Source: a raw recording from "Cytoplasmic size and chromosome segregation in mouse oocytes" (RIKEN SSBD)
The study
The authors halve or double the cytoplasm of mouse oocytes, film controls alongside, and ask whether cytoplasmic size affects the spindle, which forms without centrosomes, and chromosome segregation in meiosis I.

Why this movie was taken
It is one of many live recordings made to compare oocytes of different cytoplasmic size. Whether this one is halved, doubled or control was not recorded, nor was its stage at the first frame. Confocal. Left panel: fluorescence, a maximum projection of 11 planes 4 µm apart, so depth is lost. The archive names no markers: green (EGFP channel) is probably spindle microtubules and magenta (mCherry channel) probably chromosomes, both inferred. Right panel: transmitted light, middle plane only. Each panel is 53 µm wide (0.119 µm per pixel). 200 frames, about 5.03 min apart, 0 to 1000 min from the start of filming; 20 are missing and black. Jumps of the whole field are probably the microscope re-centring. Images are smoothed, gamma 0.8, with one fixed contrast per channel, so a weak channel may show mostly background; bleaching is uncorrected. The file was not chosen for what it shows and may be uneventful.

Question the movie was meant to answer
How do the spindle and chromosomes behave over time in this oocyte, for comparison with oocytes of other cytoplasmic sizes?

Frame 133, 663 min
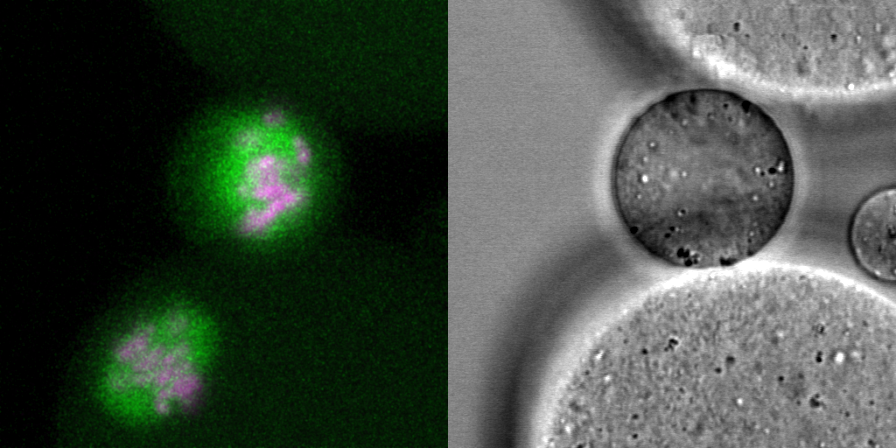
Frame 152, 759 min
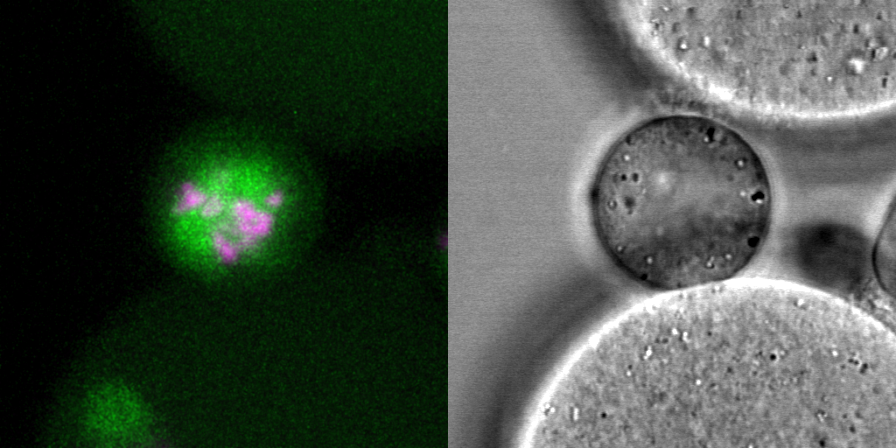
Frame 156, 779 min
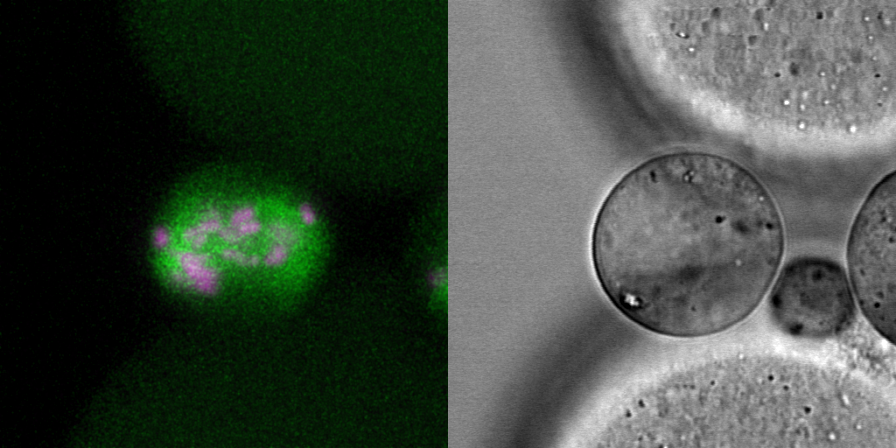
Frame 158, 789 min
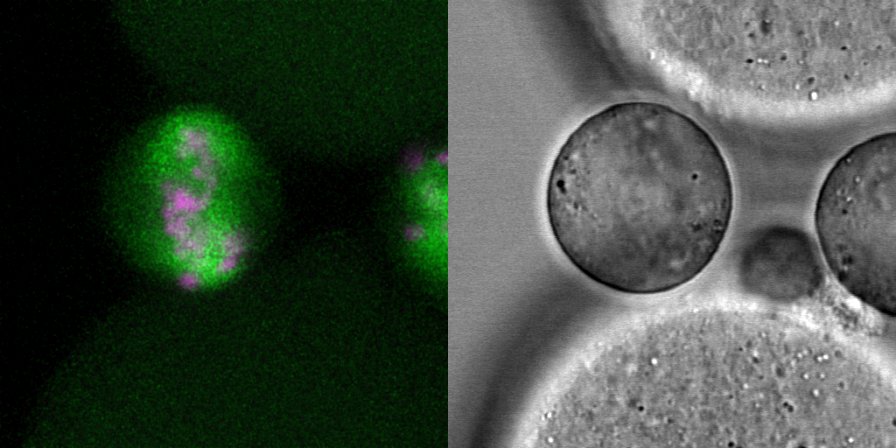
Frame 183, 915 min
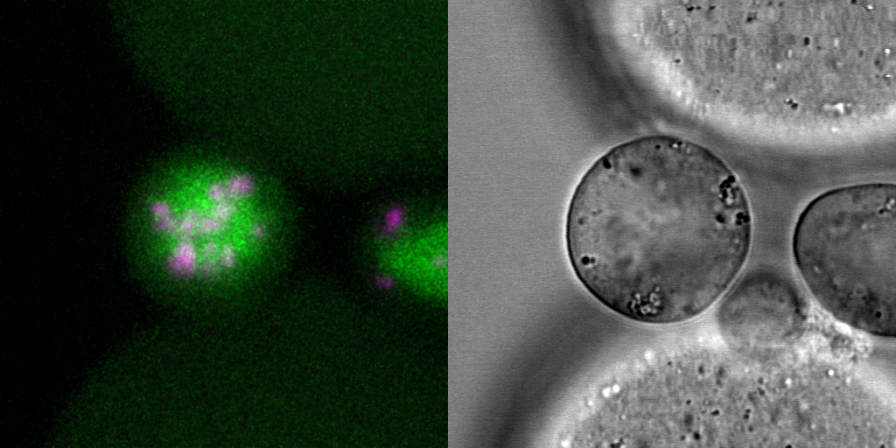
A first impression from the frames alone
The polar body builds a spindle as long as an oocyte's in a cell roughly 20 times smaller. Seen: the polar body array reaches about 20-22 µm (779, 804-824, 960-970 min) in a cell about 22 µm wide. The neighbouring oocyte's barrel is about 19 µm (678-749 min), and the followed oocyte's meiosis I spindle was 22-26 µm in a cell 57-65 µm wide at the imaged levels. Established: in embryos and extracts, spindles in cells this small usually shorten as tubulin and assembly factors become limiting. Inference: length is not scaled down here. Either the polar body inherits concentrated spindle material, or length is set by chromatin and motors until the array meets the cortex. This gives a naturally small cytoplasm inside a study of cytoplasmic size, and the array nearly touches both ends of its cell.

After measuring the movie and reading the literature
Polar body briefly stretches a spindle-like array
In one film, the small cell discarded by a mouse egg keeps a chromosome-filled microtubule array that looked as long as the egg's own spindle in only 9 of 75 measured frames, and the flattened images cannot tell true length changes from tilting.

The decisive test, three-dimensional spindle length, cannot be run: the film is a maximum projection and depth is lost. A projection alone could produce the apparent length swings if the polar body turns, and could hide two overlapping arrays. What follows is projected length in one polar body, with one comparison.

When a mouse oocyte divides it discards a small polar body. Here that cell keeps a green, microtubule-like array with chromosomes for over eight hours. The first reader noted that it is as long as an oocyte spindle in a cell twenty times smaller.

The size contrast holds: 22.1 µm against mostly 57-64 µm. The array is not haze; it stands about six-fold above the polar body's cytoplasm.

The length claim holds only briefly. Median length is 14.4 µm, and 20 µm is reached in 9 of 75 frames, within about 45 minutes. The meiosis I spindle measured 21.0 µm, and a neighbour's MII-like barrel 16.8. The array is also narrower than the meiosis I spindle (10.6 against 14.6 µm), with about a third of its estimated volume (830 against 2,310 µm³). In bulk it resembles the MII-like barrel (820), the fairer comparison because each carries one set of segregated chromosomes.

Length jumps from 13.3 to 19.5 µm in one frame interval and later falls from 19.0 to 14.5, while projected signal varies by 6%. A rotating cell would do this. Against pure rotation, the array thins as it lengthens and becomes bilobed, with chromosomes at both ends, suggesting real, perhaps anaphase-like, stretching. If so, comparing it with a metaphase spindle is not like with like.

In L47 a polar body array persists, median 15.0 and maximum 18.0 µm; its maximum equals that field's oocyte median (18.1) but not its maximum (21.0). In L8 the array disperses. In L30 the polar body leaves the field.

Inheritance of concentrated spindle material is plausible, since the thicker telophase half-spindle lies on the polar body side, but it is untested. The premise of strong shortening is weak for mouse: PMC4757572 says spindles shrink more slowly than cells in early embryos and that removing cytoplasm did not shorten them; PMC4728387 credits cytoplasmic components rather than volume. What is left as new is a single projected polar body length series.

The source paper, Kyogoku and Kitajima 2017, could not be read; its abstract does not mention polar bodies. I rate this a modest further case of weak spindle scaling, with the striking match confined to a short interval in one cell.

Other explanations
These are not mutually exclusive.
1. True absence of length scaling: a stable rod of about 20 x 10 µm, foreshortened for most of the film. For: fits the full range of L. Against: W not constant, shape changes, L47's array never exceeds 18.0 µm. About 0.25; not excludable without z.
2. Transient anaphase-like stretching or abortive division at frames 153-167. For: bilobed outline, chromosomes at both ends and middle, W thinning with slope -0.33 (constant volume predicts -0.5). Against: no furrow seen; back to 14.5 µm by frame 168. About 0.4. If true, the match with a metaphase spindle is not like with like.
3. Two overlapping arrays, one of the first reader's refuters. For: bilobed outline. Against: one connected body in most frames. About 0.15; needs z.
4. Diffuse or out-of-focus signal. Against: plateau about 169, PB cytoplasm about 26. Below 0.05.
5. Marker overexpression stabilising microtubules. Markers are not named; not testable here.

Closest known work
Nearest opened: PMC4757572 (passages). In mouse 2-cell blastomeres of altered volume, spindle length depends on cell volume and nuclear-to-cytoplasmic ratio; it also states that in early cleavage spindles shrink more slowly than cells and that, per Courtois 2012, removing much cytoplasm did not shorten them. Same: weak scaling in small mouse cells. Differs: mitotic blastomeres, not polar bodies. Left as new: one polar body length series, projected only.
PMC4728387 (passages): spindle size in mouse-pig GV transfer follows cytoplasmic components, not volume. Differs: whole oocytes.
PMC12800424 (passages): DNA-to-cytoplasm ratio in halved and doubled embryos; spindle defects, no length scaling in the passages read.
PMC3413348 and PMC3570506: tried, not in the collection.
PMC4963123 (abstract only): beta-tubulin in polar bodies, no lengths.
No paper found measuring first polar body spindle length over time.

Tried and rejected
- Thresholds as fixed fractions of the plateau (0.5, 0.6, 0.7) gave the same pattern; replaced by local-background half-height because PB cytoplasm is brighter.
- Circle fits were limited to PB radii, so they are meaningless for oocytes. For L47 the PB outline fits are poor in most frames, so no cell-size ratio is given there.
- A second PB at the right edge of the main movie also holds an array but is cut by the field edge, so not measured. It caused the spurious dips in the a check plot and was filtered out by position in a check.
- The lower oocyte's spindle from frame 119 is probably a different oocyte: the sister's spindle leaves at the top in frames 115-117. The sister's MII spindle was not measured at metaphase.
- L8's PB array before dispersal was viewed, not measured.
- Intensities were not compared between movies (contrast is per movie).
- A search for polar body division was refused, limit reached.

